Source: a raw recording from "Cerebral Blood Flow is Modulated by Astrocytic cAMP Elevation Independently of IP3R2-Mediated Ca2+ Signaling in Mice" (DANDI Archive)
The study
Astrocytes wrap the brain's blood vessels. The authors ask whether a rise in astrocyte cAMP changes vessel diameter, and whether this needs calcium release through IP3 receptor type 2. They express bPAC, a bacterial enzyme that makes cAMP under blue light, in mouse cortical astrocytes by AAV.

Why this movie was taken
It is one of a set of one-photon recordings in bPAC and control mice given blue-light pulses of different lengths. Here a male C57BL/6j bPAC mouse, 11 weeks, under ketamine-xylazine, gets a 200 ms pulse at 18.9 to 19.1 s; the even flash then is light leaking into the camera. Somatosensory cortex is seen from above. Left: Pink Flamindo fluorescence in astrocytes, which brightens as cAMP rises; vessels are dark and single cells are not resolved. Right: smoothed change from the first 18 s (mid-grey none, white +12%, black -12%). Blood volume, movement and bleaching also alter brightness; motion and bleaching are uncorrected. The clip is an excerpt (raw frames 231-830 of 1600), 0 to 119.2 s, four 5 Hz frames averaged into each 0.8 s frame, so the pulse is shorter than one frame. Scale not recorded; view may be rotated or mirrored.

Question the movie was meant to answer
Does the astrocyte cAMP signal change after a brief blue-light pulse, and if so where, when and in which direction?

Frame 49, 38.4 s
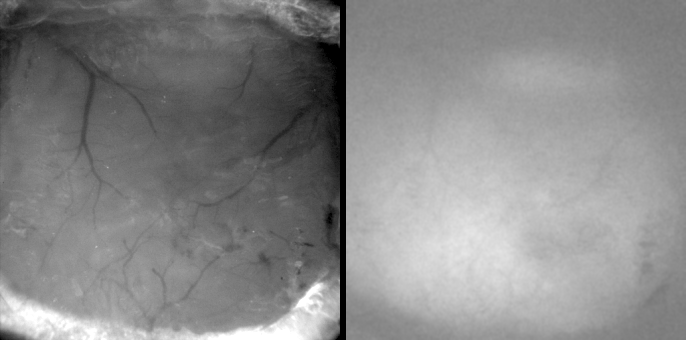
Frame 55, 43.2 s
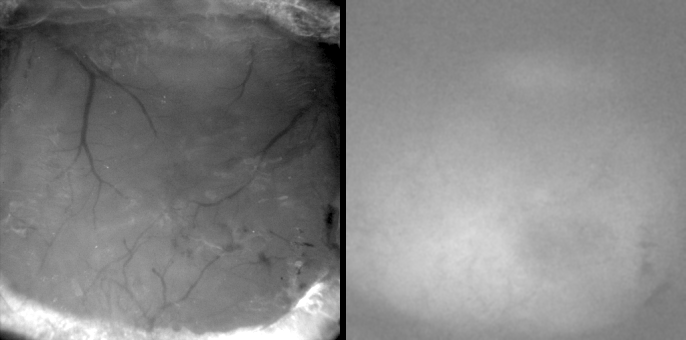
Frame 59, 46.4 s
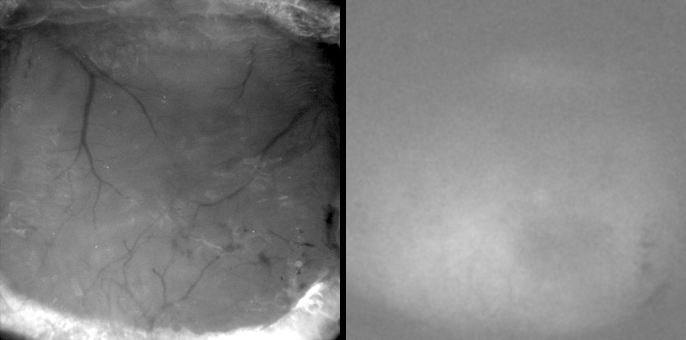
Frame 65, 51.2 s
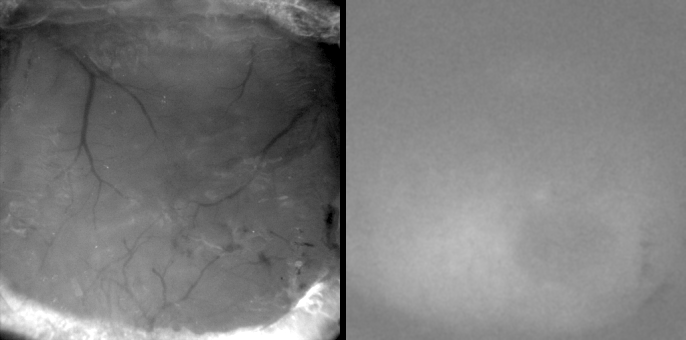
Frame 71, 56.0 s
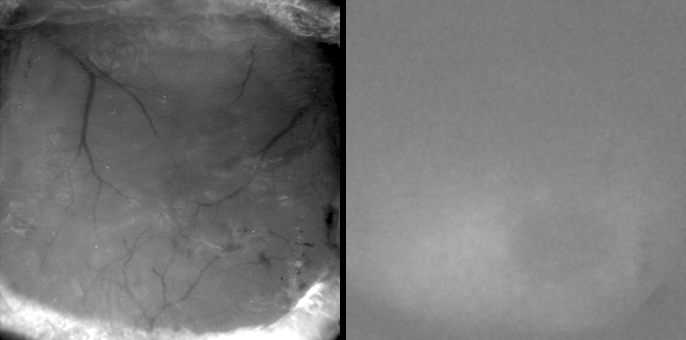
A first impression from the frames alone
A smooth, sharply bounded oval loses its cAMP-sensor signal before the tissue on both sides. Frames: at 20.0-33.6 s this area holds only a small irregular weak patch. From about 38 s a larger smooth oval emerges, is clearest at 44-56 s, and blends in by about 64-67 s. From the notes: its shortfall doubles (0.4 to 0.8%) while everything fades, and it halves near 46 s against 51-52 s around it, even where the neighbouring peak was lower. The same oval appears later after a 1 s pulse in this mouse. Inference: low sensor expression or a fixed blood veil scales a response but does not shorten it. This may therefore be an astrocyte domain with faster phosphodiesterase clearance or a lower bPAC dose, the altered core of a virus injection, or a delayed local rise in blood volume that follows cAMP. The sharp outline after a smooth peak makes duration a separate spatial variable from amplitude.

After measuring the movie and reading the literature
Oval cortex patch loses cAMP signal earlier
In one mouse, in both recordings opened, a fixed oval of cortex loses its light-triggered astrocyte cAMP signal a few seconds sooner than the tissue around it although both reach the same average peak; two other mice with the light-driven enzyme show no such oval, and the cause is untested.

In both recordings of one mouse (2 of 2), and in none of two other bPAC mice, an oval of cortex loses its astrocyte cAMP signal early. Its cause cannot be tested here: there is no staining, drug, injection map or blood-reflectance channel.

After a 200 ms blue pulse the signal rises over most of the window, holds to about 34 s, then fades unevenly. A map of the time at which each point falls to half its own peak shows an oval of about 104 x 78 px just right of the strongest zone. Inside, half-time is 46-47 s; outside, about 52 s on three sides and 49.6 s above. The contrast, -4.9 s, lies outside what the same mask gives elsewhere in this movie (-0.65 to +1.5 s). Without drift correction it is 3.4 s, so its size depends on that step but its presence does not; it is also there in the unsmoothed panel and in odd and even frames. Movement is negligible, and resting brightness has no step.

The reader's main point holds: mean peak is equal in oval and ring (7.46 and 7.49%), though the left side peaks higher, and across the whole field peak and duration do go together. The edge is graded and creeps outward, so 'sharply bounded' is too strong, and the early shortfall is not seen against the full ring.

After a 1 s pulse the oval returns, with a gap of 6.5 s. Its shortfall is largest near 50 s after the short pulse and near 88 s after the long one, when the vessels' extra darkening has mostly gone. This argues against delayed dilation, though capillary volume was not measured. The two controls show no oval but also no cAMP rise.

A simple model needs about 13% less bPAC activity, 13% faster clearance, or 12% shorter bPAC lifetime; the fits are nearly equal and all under-predict the gap. The slightly faster rise on three of four sides leans towards clearance, against my preferred reading; it is absent on the left and close to the light leak. I still prefer uneven virus expression as the simpler account, since pulse length is known to set both size and duration of this sensor's response to bPAC and AAV expression and gliosis are focal at injection sites. That is inference.

Nearest known is the bPAC and sensor work in cultured cells (PMC5544736); what remains new is a bounded area of living cortex with shorter duration at equal mean peak, in one animal. The source paper could not be read.

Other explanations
1) Faster cAMP removal (phosphodiesterase or altered astrocytes), about 28%. For: marginally best fit; faster normalised rise on three of four sides. Against: not faster on the left; the t50 ratio is not constant across pulses (1.20 then 1.12, right); rise sits beside the light leak.
2) Delayed local blood-volume rise, about 5%. For: vessels darken after the pulse; no reflectance channel. Against: the trunk's extra darkening is largest near 22-27 s and nearly gone by 46 s (200 ms) or 80-85 s (1 s), as do vessels in the oval even sooner, whereas the oval's shortfall is largest near 50 s and 88 s. Parenchymal capillary volume was not measured.
3) Fixed veil, low sensor expression or window feature alone, about 5%: these scale or offset but do not shorten a normalised trace; no baseline step. Different depth mix, about 7%, not excluded.
4) Dim spot in the blue light, about 4%: leak inside/outside 0.93 and 1.07 in controls; the leak in this mouse is mixed with sensor signal, so its own illumination is untested.
5) Sensor affinity shift, about 1%: fits worse (rms 0.274).

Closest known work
Nearest, PMC5544736 (opened, passages): Pink Flamindo with bPAC in HeLa cells; peak and duration depend on blue-light duration. Same sensor and enzyme. Left as new: a bounded area of living cortex whose duration differs at equal mean peak, in one mouse.
PMC8522238 (opened, passages): bPAC and PACmn in neurons; current decay half-times 10 and 6.4 s; no spatial domain.
PMC6981284 (opened, passages): Pink Flamindo in cortical astrocytes in vivo; cell-to-cell amplitude heterogeneity under noradrenaline, not explained by basal probe intensity; not duration.
PMC10944330 (opened, passages): AAV8 in mouse sensorimotor cortex gives focal expression and gliosis at injection sites; no cAMP.
PMC3169605 (opened, one passage): phosphodiesterase Km and saturation in HEK293 cells.
PMC10487464 (opened, passages): overlapping authors, astrocyte Gq stimulation under thinned skull; no cAMP imaging.

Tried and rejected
A flat t50 threshold took only part of the oval and overlapped poorly between movies (IoU 0.46); replaced by the ellipse fit. Shift against stretch of the decline did not decide. Adding -1 to +1.5% drift to the 1 s movie leaves the gap in every sector, 4.6-7.7 s; dropping drift correction shrinks it to 3.4 s after 200 ms. Leak maps of bPAC mice are contaminated by sensor signal. The null positions overlap and come from the upper cortex, which is smoother, so they are a guide, not a p value. One plot script failed and was rerun.
Could processing have made it? Averaging four frames to 0.8 s cannot create a 3-5 s gap, and odd and even frames agree; the unsmoothed panel shows it, so display smoothing did not. The excerpt ends before the 1 s response has fully faded, so that movie's drift is borrowed. One-photon projection mixes depths, so a depth difference could contribute.

